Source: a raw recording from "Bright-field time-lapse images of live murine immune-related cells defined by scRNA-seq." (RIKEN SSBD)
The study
Single live mouse cells were filmed in bright field, then isolated by an automated cell picker and profiled by single-cell RNA sequencing, which gave each cell its type. One set covers three cell lines (T cell, leukemia, hematopoietic progenitor), apparently imaged as a mixture (inferred from the file name); the other covers primary blood CD4+ T, CD8+ T and B cells.

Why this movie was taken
It is one of many recordings made to pair a cell's label-free appearance over time with its sequenced type; it was not chosen for any event. This cell was typed as the T cell line. No treatment or control is recorded; medium, temperature and substrate are unknown. Greyscale transmitted light, Nikon Ti2-E, 20x objective, one focal plane; brightness is optical contrast and depends on focus, not a reporter. 30 frames, 1 min apart, 0 to 29 min. The field is a 32 x 32 µm crop, enlarged 4x (0.08 µm per pixel as shown), fixed contrast, no frames dropped or averaged. The crop appears re-centred on the cell in each frame (inferred), so travel cannot be read and surroundings may shift.

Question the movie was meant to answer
What do the outline, size and internal texture of this cell look like over 29 min, and do they change?

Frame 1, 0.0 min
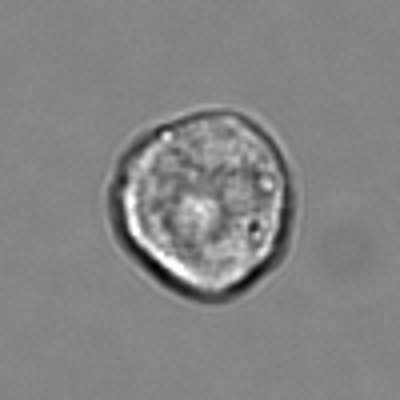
This is a single cell from a mouse T cell line, alive and unattached to any neighbour. A proliferating lymphoid cell of this kind is known to carry a large nucleus within a fairly thin layer of cytoplasm holding mitochondria, vesicles and lipid droplets. Beneath the membrane, an actomyosin cortex pulls inward against cytoplasmic pressure: even tension rounds the cell, whereas local weakening or actin growth makes blebs, ruffles or a leading edge. The recording asks how much this surface and interior rearrange over half an hour, before sequencing names the cell.

The cell now looks intact and weakly polarised at most. It measures roughly 14 to 15 µm across, large compared with a resting blood T cell and in keeping with a growing line. Its edge is continuous and gently angular, with no uropod, lamellipodium or cleavage furrow, so cortical tension probably dominates but is not perfectly even. Inside, the cytoplasm and nucleus merge into a mottled texture; the paler central patch could be nuclear material or a nucleolus, but no nuclear envelope can be traced. A few compact, highly refractile granules near the periphery are probably lipid droplets or vesicles, and unlabelled light cannot tell which.

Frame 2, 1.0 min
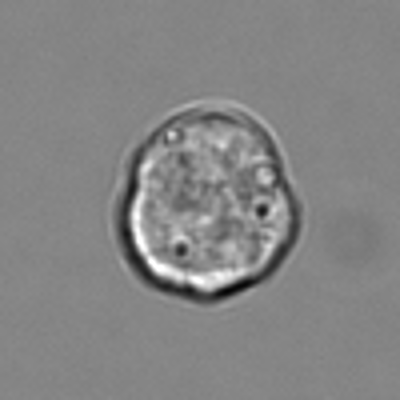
The cortex is actively reshaping the cell on a one-minute timescale. The gently angular outline has become a smooth dome on one side above a broader body, with a shallow indentation on each flank where they meet and a blunt point at the opposite end. Overall size is about the same, so the cell is probably redistributing cytoplasm rather than swelling. A likely cause is uneven actomyosin tension, with a slightly tighter band at the shoulders and a softer cortex bulging at the dome. The indentations are too shallow to call a cleavage furrow, and one frame cannot separate a broad bleb from actin-driven protrusion.

The interior also rearranged: the pale central patch has broken up, and a compact dark granule now stands out in the cytoplasm near the opposite end. The patch is therefore poor evidence for a fixed nucleolus. Granules may have moved, but the cell rolling or shifting through focus could produce the same changes.

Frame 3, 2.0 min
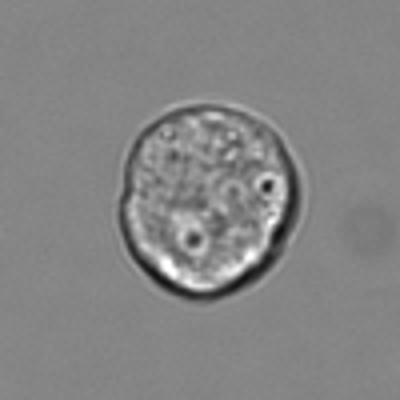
The cortex is evening out, and the cell has relaxed toward a rounder shape within a minute. The dome now runs smoothly into the body, the blunt point has become a broad curve, and only a small nick remains on one flank, with a slight new dent low on the opposite side. Overall size is little changed. Such quick reversal suggests a transient local difference in cortical tension, probably evened out as actomyosin redistributed, and argues against a cleavage furrow or a stable leading edge.

The two dark granules persist about 7 µm apart, but the line joining them has turned by roughly 10°, each having moved 1 to 2 µm. Keeping their spacing while turning fits rotation of the cell or its contents better than independent transport, although two granules are a small sample. The bright granule by the shoulder is no longer distinct and the fine texture looks sharper, so tilt or a focus shift probably contributes.

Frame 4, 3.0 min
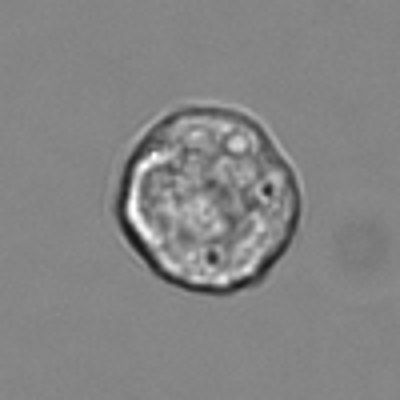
The cell keeps rounding, but its cortex is still uneven. It has shortened slightly along its long axis, to about 15 µm, with little change in width, and the flank nick has smoothed away. The domed end is now set off by flattened shoulders, and a strong refractile band inside one flank bends inward below it. This band could be the edge of the dense nuclear region or a cortical layer at the base of a broad bulge; without a label, neither can be confirmed.

One dark granule stays almost fixed relative to the outline while the other moves about 2 µm toward the cell edge, their spacing still near 7 µm. Rotation of the whole cell should have moved both, so this weakens my earlier rotation reading and makes local cytoplasmic flow or organelle transport more likely, although tilt remains possible. A pale round body, nearly 2 µm across, is now distinct near the dome, probably a vesicle or droplet; it may simply have come into focus.

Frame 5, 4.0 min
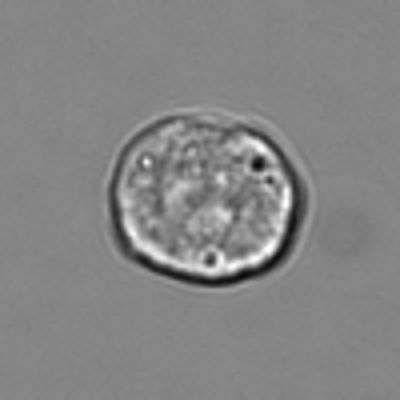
The cell has redistributed its contents sideways rather than swelling. It shortened along the former long axis from about 15 to 13.5 µm and widened to about 15.5 µm, leaving its projected area nearly unchanged. The domed end has flattened with a shallow dent, and one flank bulges slightly. Cortical tension has probably shifted again, though a roll of the cell could also present a different profile.

The refractile band inside one flank is gone, and a bright lining now follows the end opposite the dome and the bulging flank. This weakens the nuclear-edge reading and favours refraction at a sloping cell margin.

The granule at the far end stays within about 0.5 µm of its place. Near the other, the pale body has vanished and a larger dark granule sits about 2 µm away, beside a smaller one. They are probably the same pale body, inverted in contrast by a focus change, and the original granule, although a swap of identities is possible.

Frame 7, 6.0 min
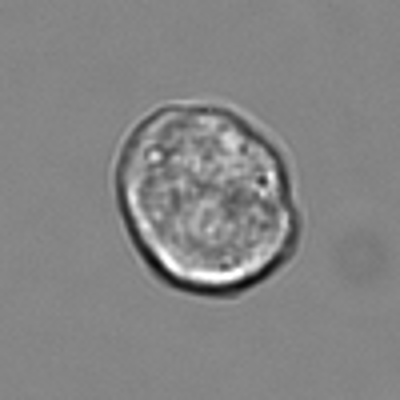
The cortex has drawn the cell out along a new axis without enlarging it. Over two minutes the wide profile became an oblique oval of about 16 by 14 µm, with projected area close to its earlier value. A broad bulge first formed at the domed end beside a flattened shoulder; that end has since flattened, and a sharp notch now marks the flank, with a low bulge beyond it. Local actomyosin contraction probably pinches the flank and pushes cytoplasm elsewhere. The notch is one-sided, so it gives no evidence of division.

The pale granule near the domed end moves less than 1 µm, and the line from it to the far-end granule barely turns while lengthening from about 9 to 10 µm. The cell is therefore deforming around its contents more than spinning in the plane, though tilt remains possible. The far-end granule has faded to small specks, and the former pair is now one distinct dark granule; defocus could explain both, so neither fusion nor loss can be claimed.

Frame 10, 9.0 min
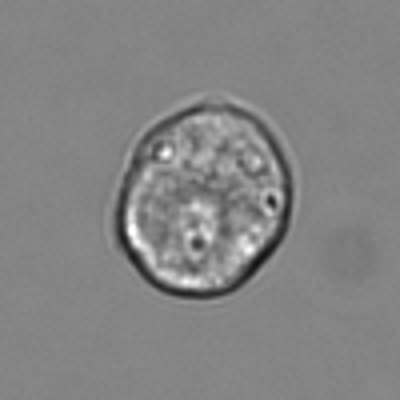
The cortex reseals its notch and the cell relaxes to a smoother oval of about 15.5 by 14 µm, with little change in projected area. The one-sided pinch is gone within a minute; a bulge and dent then appear on the same flank and soften to a flattened facet. Local actomyosin tension is probably rising and falling there, without commitment to a leading edge or furrow.

The contents turn as well. The far-end granule, the flank granule and two pale bodies near the domed end all shift in the same rotational sense, by roughly 10 to 30°, which revives the rotation reading I had played down. Their unequal turns, and the far-end granule's roughly 2 µm displacement inward from the margin, mean tilt, cytoplasmic flow or transport must add to a simple spin. That granule darkened again after fading, so defocus explains its apparent loss. The flank granule briefly resolves as a pair, then looks single again, which argues against lasting fusion at 6 min.

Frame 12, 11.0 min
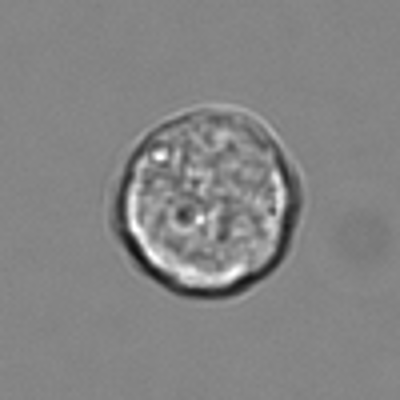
The cell pushes out its domed end and pulls it back within about two minutes, again without enlarging. At 10 min that end forms a blunt cone with straightened sides, lengthening the cell to about 16 µm; by 11 min it has retracted to a near-round profile of about 15.5 by 14.5 µm. A softer patch of cortex probably yielded and then regained tension, although brief actin-driven protrusion would look alike. The retraction argues against a lasting leading edge.

The far-end granule moves about 2 µm further inward during the first minute, then slows. The pale body beside the shoulder and the flank granule each stay within about 1 µm, so in-plane spin, favoured in my last note, does not explain this interval. Cytoplasmic flow or organelle transport could carry one granule alone, but a roll about an axis near the two quiet bodies could too. The flank granule's fading and the other's broader, ringed appearance suggest a depth or focus change, not altered organelles.

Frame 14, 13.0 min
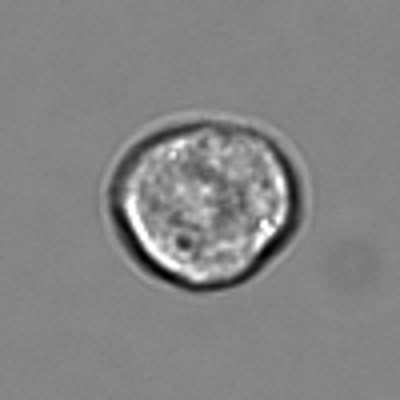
The cortex elongates the cell toward its domed end, then reverses within a minute. By 12 min the domed end has extended again and the cell measures about 15.5 by 14 µm; by 13 min that end is flattened, the long axis has swung nearly crosswise, and a dent marks one flank near the far end. Projected area changes little. Actomyosin tension is probably shifting around the surface, pushing cytoplasm back and forth, although a roll of the cell could present a similar new profile.

The far-end granule returns about 2 µm toward the margin, mostly in the first minute, undoing part of its inward travel, so steady directed transport now looks less likely. Its spacing from the pale shoulder body grows from about 5 to 7 µm, then holds although the cell shortens. Their opposite angular shifts rule out a simple in-plane spin; oscillating flow or roll remains possible. The shoulder body has dimmed, probably through a focus change, so its loss cannot be claimed.

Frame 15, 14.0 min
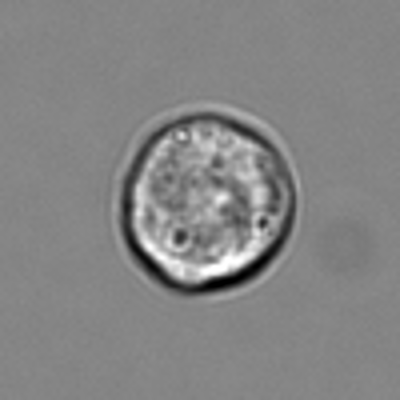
The cortex reverses again, drawing in the broad flanks and lengthening the cell between its domed and far ends. The crosswise profile of about 15.5 by 13.7 µm becomes a nearly round one of about 14 by 14.6 µm, with similar projected area. The flank dent fills out, while the far end forms a low, blunt bulge between two shallow concavities. Shifting actomyosin tension and cytoplasmic displacement probably explain this, though a roll could contribute. The formerly dented flank loses its bright lining and shows a dark crescent inside its margin, perhaps a thin bulge or a changed edge slope.

The far-end granule moves only about 0.5 µm relative to the outline. The pale shoulder body moves about 1.3 µm toward the domed margin, increasing their spacing from about 7 to 8 µm; local deformation or tilt fits better than in-plane spin. That body is distinct again, supporting defocus rather than loss. A dark granule replaces bright spots near the former dent, probably through contrast inversion.

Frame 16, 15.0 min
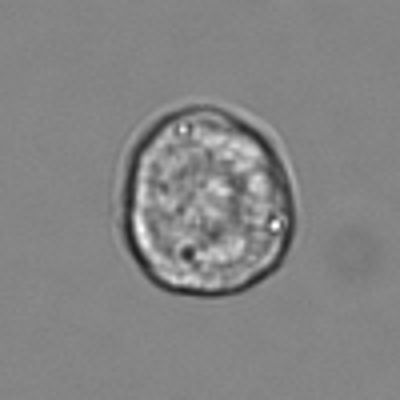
The cortex continues to lengthen the cell between its domed and far ends, and this time the projected outline grows by about 5%. Over the minute the cell goes from nearly round to an oval of about 15.5 by 14 µm, the flanks narrowing only slightly and the domed end a little more tapered. Lengthwise squeezing by shifting actomyosin tension would need the flanks to draw in further, so the cell probably also relaxes and spreads flatter, bringing volume back into the imaged outline. A focus change or roll could look alike: the dark margin and bright lining thin at the same time. The far end's small bulge and flanking concavities merge into a broad curve, leaving a flat facet on one side, so that bulge was transient.

The contents stretch with the cell: the far-end granule moves about 1.5 µm toward its margin, while the shoulder body moves less than 0.5 µm, widening their spacing from about 8 to 10 µm. That exceeds the cell's own lengthening of about 0.8 µm, so flow, transport or tilt must add to simple stretching. The dark flank granule is probably now the bright spot about 1 µm closer to the margin, inverted by a depth or focus change.

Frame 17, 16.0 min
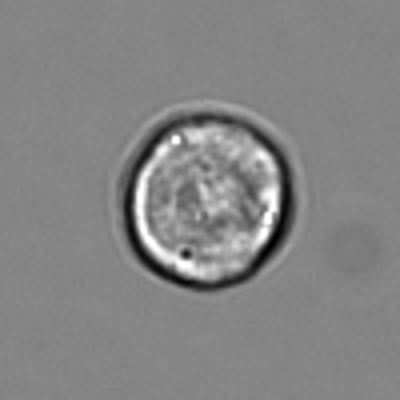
The cell recoils from its lengthened shape into a rounder one, shortening from about 15.5 to 14.5 µm between its domed and far ends. The flanks do not widen, staying near 14 µm, so the projected outline appears 5 to 8% smaller, back to its compact size of two minutes before. A more even cortical tension could be rounding the cell and pushing volume upward, out of the imaging plane. The thicker dark margin and stronger bright lining would fit steeper sides, but a focus change produces the same look and could alter the apparent size, so real volume loss cannot be inferred. The flat facet beside the far end persists with a shallow dent, so tension there is still uneven.

The shoulder body moves about 1 µm toward the far end and its flank margin, while the far-end granule barely moves. Their spacing falls from about 10 to 9 µm, close to the cell's own shortening, so simple deformation explains this interval better than the last. The flank granule is lost against the bright lining.

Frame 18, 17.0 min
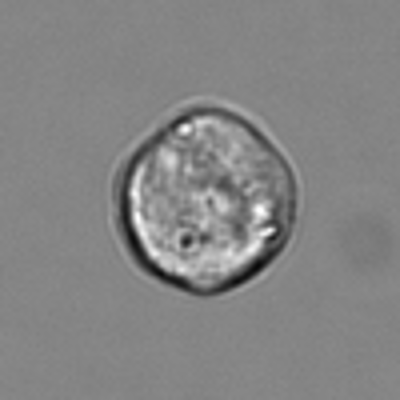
The cortex yields again within a minute, and the compact rounded cell spreads into a blunt diamond. It lengthens from about 14.5 to 15.2 µm while its width rises only slightly, so about half of the projected area lost at 16 min returns. So quick a partial recovery supports flattening, tilt or focus, rather than real volume loss, as the cause of that dip. The far end draws to a blunt point beside a shallow concavity, and one flank bulges with a thin margin. Smoother, less granular cytoplasm there separates the bright inner lining from the edge, as in a broad bleb, though a shallower edge slope could look alike.

The shoulder body and far-end granule both shift about 1 µm toward the domed end, their spacing staying near 9 µm although the cell lengthens. A shared flow or roll therefore fits better than the simple deformation of the last interval. A bright-and-dark body at the bulge's base may be the lost flank granule.

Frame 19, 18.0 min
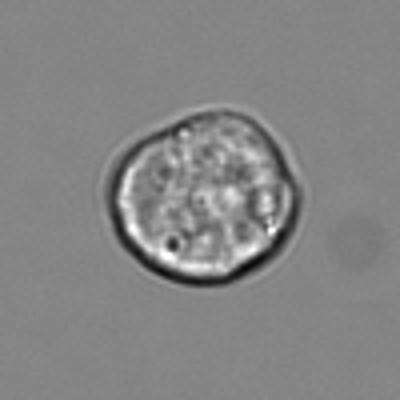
The cortex pulls in the far end's point and pushes the cell out sideways, with little net change in projected area. Within a minute the blunt diamond shortens from about 15.2 to 14 µm and widens from 14 to 15.4 µm. The far end is now a broad curve with a flattened facet beside it, so its point was transient. On the formerly bulging flank, the smooth outer zone narrows, and a darker margin with a bright inner arc replaces the thin edge. This could be a bleb rebuilding its actin cortex and retracting, but a steeper edge would look similar. The domed end now forms an off-centre, thin-margined lobe beside the flattened shoulder, probably where cortical resistance is lower.

The far-end granule moves about 1 µm toward the opposite flank, while the shoulder body moves only about 0.5 µm. Their spacing stays near 9 µm despite the shortening, so local flow or roll must add to simple compression. The shoulder body has dimmed, perhaps through defocus.

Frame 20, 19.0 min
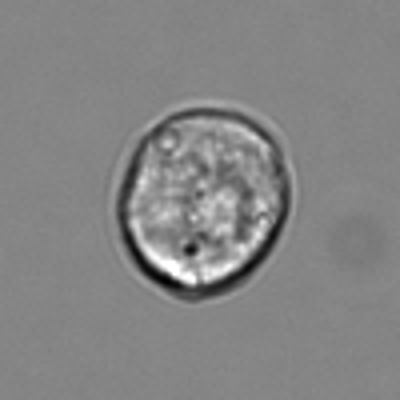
The cortex reverses the sideways spread and draws both flanks in, lengthening the cell again between its domed and far ends. It goes from about 14 to 15 µm long and from 15.4 to 13.7 µm wide, with projected area nearly unchanged, so cytoplasm is probably pushed lengthwise by shifting actomyosin tension. The off-centre lobe broadens into a smooth domed end, while the far end regains a low blunt bulge outside the bright lining. This could be locally soft cortex, though a sloping edge would look similar.

The contents also turn together. The far-end granule and shoulder body each move about 1.4 µm in opposite directions, holding nearly 9 µm apart while their line swings about 17°; the refractile body on the flank shifts by roughly 10° in the same sense. In-plane rotation, of the whole cell or its contents, therefore fits this interval better than local flow, with deformation added. The shoulder body is distinct again, which supports defocus for its dimming at 18 min.

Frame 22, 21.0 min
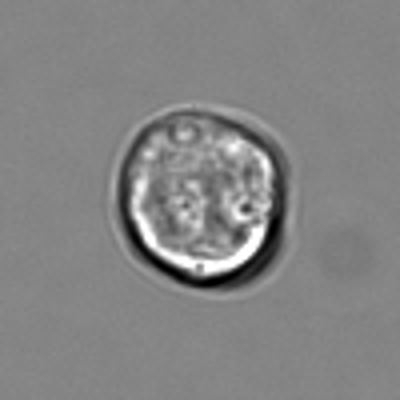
The cortex pinches one flank and releases it within a minute, then draws the cell into a compact, rounder form. At 20 min a sharp notch separates the far end from a bulging flank, widening the cell from about 13.7 to 14.7 µm. By 21 min the notch has resealed and the cell measures about 14.5 by 13.8 µm. Local actomyosin contraction probably made the notch, which, like the one at 6 min, is one-sided and gives no evidence of division. The projected outline is now slightly smaller than at 19 min, with a heavier dark margin and bright lining, much as at 16 min. Rounding into depth or defocus therefore remains likelier than volume loss. A fainter crescent outside the former notch may be a low bleb or sloping edge.

The shoulder body slides about 1 µm toward the domed end's centre, then slows. The far-end granule barely moves by 20 min; at 21 min only a smaller dark speck within the bright lining, about 2 µm nearer the far margin, could be the same body, carried outward or out of focus. A dark granule appears near the flank, about 6 µm from the far-end granule's last clear place, and is more plausibly the refractile flank body inverted by focus than that granule relocated, though a roll could confuse them.

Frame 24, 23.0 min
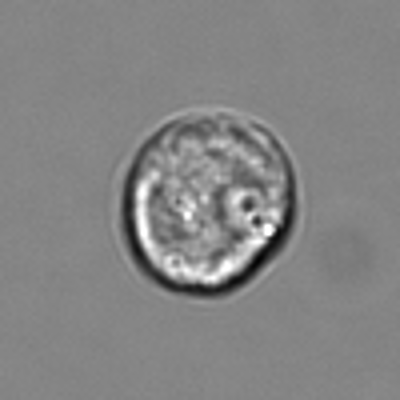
The cortex reopens the compact cell between its domed and far ends, first unevenly and then smoothly. At 22 min shallow shoulders set off the domed end; by 23 min they have filled out, and the cell is about 14.9 by 13.8 µm. The projected outline regains roughly 5% as the dark margin and bright lining thin, supporting flattening or focus change over real volume change. The crescent outside the old notch merges into the margin, then gives way to a straight facet, as expected if a low bleb retracted, though a changing edge slope could look alike. Bands parallel to the thin margin near the domed end may be cortical or membrane folds.

The dark flank granule moves less than 0.5 µm. A second granule sharpens about 1.5 µm away, probably through focus. The shoulder body shifts about 1 µm toward its shoulder, enlarging into a ring, then becomes unidentifiable, so tilt or defocus is likelier than loss. A ringed speck near the far end may be the missing granule.

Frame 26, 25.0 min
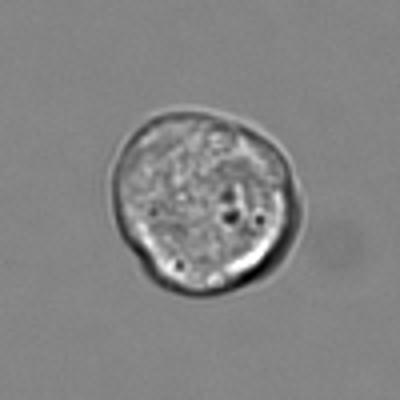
The cortex first makes the cell angular, then relaxes it around the domed end while indenting one flank. By 24 min one side of the domed end has flattened and the opposite end bulges bluntly. By 25 min that bulge is a broad curve, and a shallow dent marks the flank away from the dark granules. The cell is now about 15 µm across, with a projected outline slightly larger than at 23 min. Thinner margins around much of it favour flattening or focus change over growth. Actomyosin tension is probably still shifting locally, while a dark crescent outside the other flank may be another low bleb or sloping edge.

The far-end speck returns as a distinct dark granule within 0.5 µm of its 23 min place, supporting its identification as the missing granule. A pale body reappears near the domed end at 24 min, probably the shoulder body, so defocus still explains its disappearance. The two dark flank granules become three as the bright spot beside them disappears; contrast inversion with 1 to 2 µm inward shifts is likelier than a new organelle.

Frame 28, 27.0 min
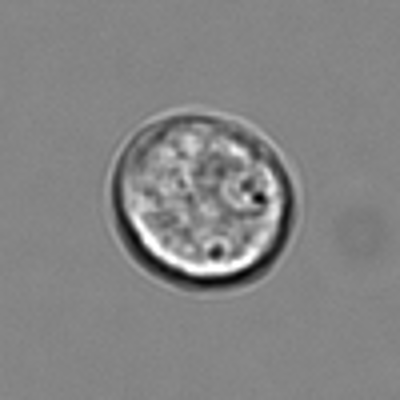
The cortex first tightens unevenly, then relaxes into a smooth, rounded profile. By 26 min the flank dent has filled and straight facets meet at blunt corners, one at the far end and one beside the dark granules. By 27 min both corners have rounded off and the cell measures about 15 by 14 µm, probably because local differences in actomyosin tension have eased; it stays slightly oval, less round than at 14 or 16 min. The dark crescent has also merged into the margin, so any bleb there was brief. The projected outline is 5 to 10% smaller than at 25 min, with a heavy dark margin and bright lining, as at 16 and 21 min. Rounding into depth or defocus is again likelier than volume loss.

The three flank granules appear as one ringed granule, then a pair nearer the margin. A dark granule then appears about 3 µm from the far-end granule's 25 min place. If it is the same one, it turned in the same sense as the flank granules and the pale body near the domed end, each by roughly 20 to 40°. Three sites turning together suggest rotation of the cell or its contents. The granule's inward shift requires added tilt or flow, and its absence at 26 min leaves its identity uncertain.

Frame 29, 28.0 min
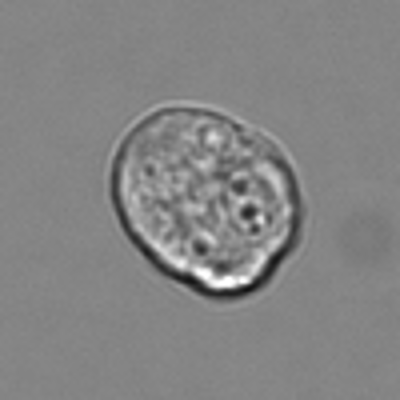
The smooth, rounded profile of 27 min does not last. Within a minute the cell stretches obliquely from about 15 by 14 µm to 16.5 by 14 µm, and its far end pushes out as a blunt bulge between two shallow concavities, as at 14 min. Tighter cortex on either side probably squeezes cytoplasm into a softer patch, although actin-driven protrusion could look alike. With concavities this shallow and no sign of two daughters, it is not a cleavage furrow. The shoulder on the granule side has a thin margin outside a darker inner line, perhaps another low bleb or a sloping edge. The outline regains roughly 8 to 10% as the margin thins, again favouring flattening or focus over growth.

The far-end granule, the main flank granule and a pale body near the domed end all shift in the same sense by roughly 15 to 20°, supporting rotation. This turn runs opposite to the one between 25 and 27 min and undoes much of it, so the contents are rocking rather than spinning steadily. A second flank granule does not follow, and the dark ones move up to 1 µm inward, so tilt or flow contributes. Three flank granules are distinct again, so their merging at 26 min was probably optical.

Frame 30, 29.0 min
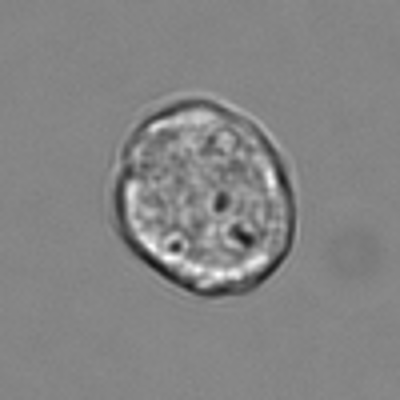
The cortex withdraws the far-end bulge within a minute, filling its two concavities into a broad curve, so this was another transient soft patch. The cell is now a blunt oval of about 16 by 14 µm, with its projected outline nearly unchanged, so the withdrawn cytoplasm has probably been taken up elsewhere rather than lost. A small nick with a faint outer crescent appears on the flank opposite the granules, perhaps a local pinch or low bleb.

The far-end granule, two flank granules and the pale body continue to turn in the sense of the last minute, by roughly 10 to 35°, strengthening the rotation reading. One flank granule also moves nearly 2 µm inward while the far-end granule moves slightly outward, so tilt or flow is added. The main flank granule looks elongated, probably overlapping its small neighbour rather than fusing.

Over 29 min this T-line cell repeatedly changed shape and interior arrangement, but showed no sustained growth, division or lasting front. If the granules were followed correctly, the far-end, flank and pale bodies kept their order around the cell, so it rocked back and forth without turning over. Fluctuating actomyosin tension, with rocking, remains the likeliest explanation.

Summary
This movie shows one live, unattached cell of a mouse T cell line whose surface keeps changing shape without committing to a front, a tail or division. In animal cells generally, gradients in actomyosin cortical tension drive many shape changes (PMC9481927), because cytoplasm under pressure is pushed toward softer regions. That probably explains the minute-scale reversals here. The domed end extended and retracted at 10 to 13 min. One-sided notches formed by 6 and 20 min, each resealing within a minute. The far end bulged briefly at 14, 17, 19 and 28 min. Between these events the cell relaxed to a rounder form, most clearly around 14 to 16 min. Its axes stayed within about 13.5 to 16.5 µm. The projected outline shrank at 14, 16, 21 and 26 to 27 min and recovered each time, at least in part, which fits rounding into depth or defocus better than volume loss. Granules changed position and contrast, sometimes turning together. They turned one way from 25 to 27 min and back from 27 to 29 min, and the main bodies kept their order around the cell throughout, so it probably rocked rather than rolled over, with cytoplasmic flow added. Actin and myosin were not labelled, so this mechanism is inferred.

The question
The movie answers this partly. Outline is answered clearly: it is continuous, rounded to angular, and changes from minute to minute, as shown by the notch at 6 min, the oval at 15 min, the compact profile at 21 min and the blunt oval at 29 min. A leukemia cell filmed on what its file name suggests is the same plate kept its outline and texture almost fixed, its projected area varying by only a few per cent, so recording jitter is unlikely to explain these changes. Size is answered fairly well: the cell stays about 14 to 15 µm across on average, with reversible 5 to 10% changes in projected outline and no sustained growth. Volume cannot be measured in one plane. Texture is answered least well: it stays mottled with a few compact granules, and its fine pattern is largely replaced from minute to minute in most intervals, but tilt and focus changes can invert, hide or sharpen features. No nuclear envelope can be traced. Restless outlines are not shared by every cell of the line: one other T-line cell was similarly angular, while another stayed smooth and round as its granules moved. Nothing here shows which features are specific to this cell type.

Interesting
1. The compact, heavy-margined states recur at 14, 16, 21 and 27 min, at irregular intervals of 2 to 6 min. They could reflect repeated cortical contraction without a fixed period, but few dips and possible movement in depth make confidence low. Faster z-stacks with a myosin reporter, with and without blebbistatin, would test it.

2. The cell deforms with little apparent travel. A faint out-of-focus feature beside it shifts by about 1 µm per minute relative to the cell, wandering over 2 to 3 µm and ending within 0.5 µm of where it began. If that feature is fixed to the field, the cortex is active without productive migration, perhaps because adhesion or confinement is lacking. Confidence is low to moderate. Uncropped tracking on bare and ICAM-1-coated surfaces would test it.

3. The cell rocks but seems to keep its orientation. The far-end granule, the flank granules and the pale body stay in their own sectors for 29 min, and the turn of 25 to 27 min is reversed by 29 min. A weak attachment or a settled heavy side could hold it, but granules were lost at times and had to be re-identified, so confidence is low. Volumetric imaging with lipid-droplet and lysosome dyes, together with adhesion blocking, would test it.

